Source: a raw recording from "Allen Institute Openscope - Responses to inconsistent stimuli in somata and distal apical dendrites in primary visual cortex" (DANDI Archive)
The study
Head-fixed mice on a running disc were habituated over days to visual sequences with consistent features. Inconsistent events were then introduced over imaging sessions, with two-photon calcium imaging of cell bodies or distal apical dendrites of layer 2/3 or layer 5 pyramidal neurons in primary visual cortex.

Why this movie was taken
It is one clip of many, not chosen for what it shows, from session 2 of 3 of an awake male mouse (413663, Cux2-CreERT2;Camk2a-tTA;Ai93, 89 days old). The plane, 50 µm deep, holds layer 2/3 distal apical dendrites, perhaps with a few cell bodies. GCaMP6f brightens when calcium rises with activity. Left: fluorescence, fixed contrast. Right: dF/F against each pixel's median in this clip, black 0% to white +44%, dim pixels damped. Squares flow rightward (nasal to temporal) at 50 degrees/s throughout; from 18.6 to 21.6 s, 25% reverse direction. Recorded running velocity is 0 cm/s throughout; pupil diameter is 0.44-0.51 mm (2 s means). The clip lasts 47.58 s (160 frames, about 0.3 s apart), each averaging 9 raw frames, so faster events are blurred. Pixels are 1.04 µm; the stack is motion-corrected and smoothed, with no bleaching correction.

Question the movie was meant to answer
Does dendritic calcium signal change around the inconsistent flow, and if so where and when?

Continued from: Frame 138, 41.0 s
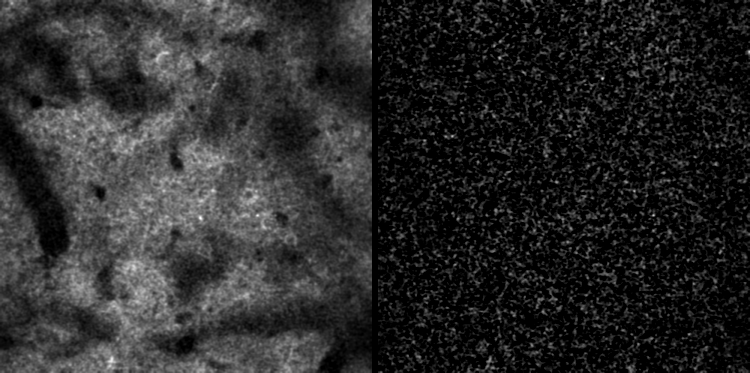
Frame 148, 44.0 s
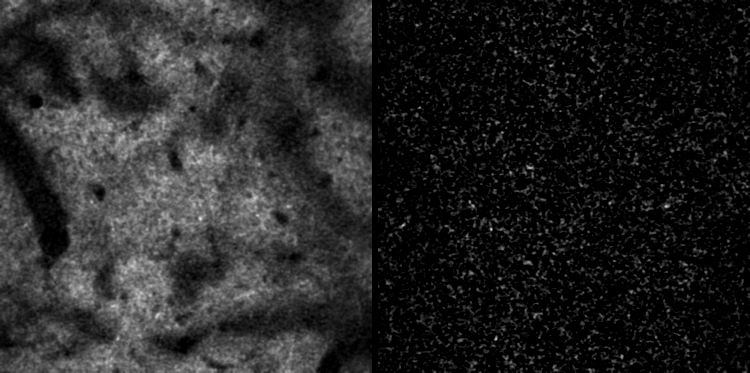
Two separate tuft events rose and fell within these three seconds, with small repeated signals between them. By 41.3 s calcium filled a dendrite about 50 µm long in the part of the field away from the large vessel, with two shorter pieces near it, at over 50% dF/F. Most of it had gone by 41.6 s. No event in this clip had lit it along that length before, so it is probably a different neuron's branch.

By 42.8 s the bent segment, its thin branch and the margin segment fired again in the arrangement seen at 33.8, 36.8 and 39.8 s, weakly, together with a few mid-field and lower pieces. A fourth firing strengthens the case for one tuft, or a tightly co-driven group.

At 41.9-42.2 s and again at 43.1 s a compact site in the upper mid-field was active, more strongly the second time. It belongs to the set that fired at 9.9 and 20.9 s, and at 43.1 s other members of that set were faintly active beside it. This looks more like weak recruitment of a known set than a purely local hotspot. Only a few faint spots remain. About 22 s after the reversal, ongoing activity continues without a lasting rise.

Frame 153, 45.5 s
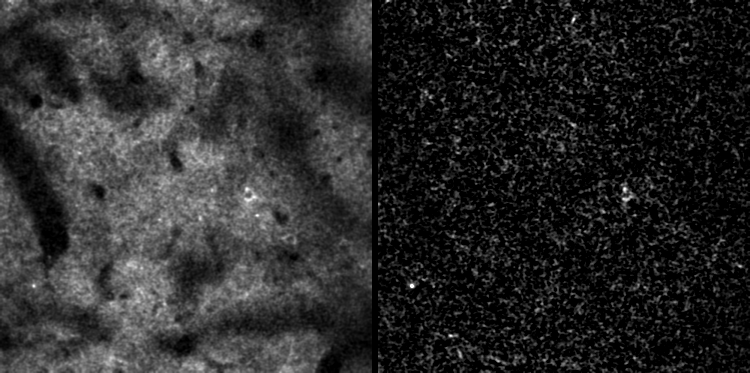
Several tuft branches switched on almost together after about 1.2 s of near-silence, while the flow stayed consistent and the mouse still. Until 45.2 s calcium rose only in an occasional tiny spot. By 45.5 s it was high in a tight, hooked cluster of spots about 15-20 µm across, on the side of the field away from the large vessel, and in one compact spot below that vessel's lower end. Both are bright in raw fluorescence. Shorter, weaker segments lit near the upper and lower margins.

The spot below the vessel and the lower-margin pieces lie where they lit together at 16.2 s, so they probably form another recurring set. The hooked cluster was not part of it then, and lies over 200 µm away, so a second, co-active neuron is more likely than one shared tuft. The cluster is probably a bent or branching dendrite passing in and out of the plane, though grouped boutons are possible. The signal also rose across the field, inside the vessels too, which fits wide activity including cells out of focus. Coming about 24 s after the reversal, this again favours ongoing activity.

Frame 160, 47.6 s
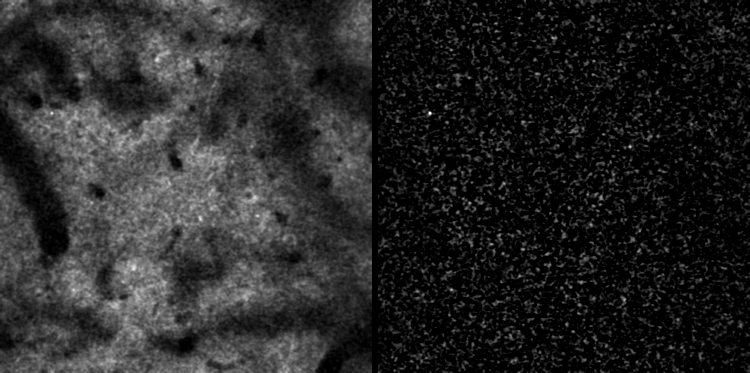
The clip ends as it ran for most of its length, with known groups of tuft branches briefly taking turns. By 45.8 s the spot below the large vessel had faded, while the hooked cluster kept about 60% of its signal, reaching baseline by 46.1 s. Meanwhile the close pair of the upper field lit for at least the sixth time, with part of the curved dendrite of 26.0 s beside it. The pair persisted to 46.1 s as the curved dendrite faded, so these are probably two different branches. At 46.4 s a short segment lit elsewhere; then single spots came and went. Now only a spot near the vessel's upper part stands out, visible since 46.7 s with varying strength, which suggests repeated local activity in a bouton or crossing branch.

Over the whole clip, tuft calcium rose in brief, sparse events before, during and after the reversal, mostly at sites used more than once. The forked dendrite fired about half a second into the reversal, but it had fired more strongly before it and fired weakly afterwards, so nothing is clearly tied to the reversal. One reversal cannot exclude a weak or branch-specific response; that needs many repeats.

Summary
Layer 2/3 pyramidal neurons spread apical tufts through this layer 1 plane. There, from other work, feedback from higher areas meets spikes travelling up from the soma, and both can raise dendritic calcium. In this movie the tufts were mostly near baseline, broken by brief events in sets of branches, many of which fired more than once. Under consistent flow, a column of branches fired at 1.2 and 6.9 s, a thick fork at the margin at 1.8 s, five spots at 2.4 s, about eleven pieces at 9.9-10.2 s, and other branches at 15.9-16.8 s. During the reversal (18.6-21.6 s) the fork fired again at 19.1 s and the 9.9 s set again at 20.6-20.9 s, both more weakly. Afterwards, branches spanning about 250 µm fired once at 27.5 s, the five spots returned at 31.7 s, and another tuft fired at 33.8, 36.8, 39.8 and 42.8 s. The larger events probably reflect somatic spikes invading tufts, the isolated spots local input or boutons. The mouse never ran, so running did not drive them.

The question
The movie answers this only partly. Dendritic calcium did change during inconsistent flow. The fork opposite the large vessel rose faintly by 18.9 s and reached about 47% dF/F at 19.1 s, roughly half a second after onset. About ten pieces, mostly in the upper field, followed at 20.6-20.9 s, and the tufts were quiet by 21.2 s. However, the same fork reached nearly 80% at 1.8 s, and the same upper-field set was stronger at 9.9 s. The total active area during the reversal was not unusual for this clip. With about three clear fork events in 47 s, one would fall in a 3 s window by chance roughly one time in six. So I saw no change clearly tied to the reversal and no lasting after-effect. Of three other clips of this paradigm, only one, from another mouse, showed clearly more active area during inconsistent flow. With one reversal and 0.3 s averaging, a weak or branch-specific response cannot be excluded.

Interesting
First, the same sets of branches returned seconds to half a minute apart, at unchanged places: 2.4 and 31.7 s, 9.9 and 20.9 s, and four times from 33.8 to 42.8 s. I am confident of the recurrence, moderately so that each set is one tuft; stable co-driven groups would look alike. In layer 5, branches of one neuron rise together [PMC6974354], but in layer 2/3 slices back-propagating spikes fail to raise calcium in some branches [PMC8979587], so a set may be only part of a tuft. If a mismatch recruits anything here, it may be existing sets rather than new ones. Sparse labelling with simultaneous soma and tuft imaging over many reversals would test both.

Second, the fork's arms cleared before its junction at both 1.8 and 19.1 s, as the larger surface-to-volume ratio of thin processes predicts. Confidence is moderate, since a larger load or longer firing at the junction would look similar. Faster volumetric imaging with a calcium-insensitive structural marker would test it.

Third, the fork and the tuft of 33.8 s sometimes fired together and sometimes apart, and a spot beside the large vessel, up to about 350 µm away, joined that tuft three times. This suggests small groups of neurons sharing input; confidence is low to moderate. Silencing feedback axons from higher visual areas while imaging would show whether they drive it.

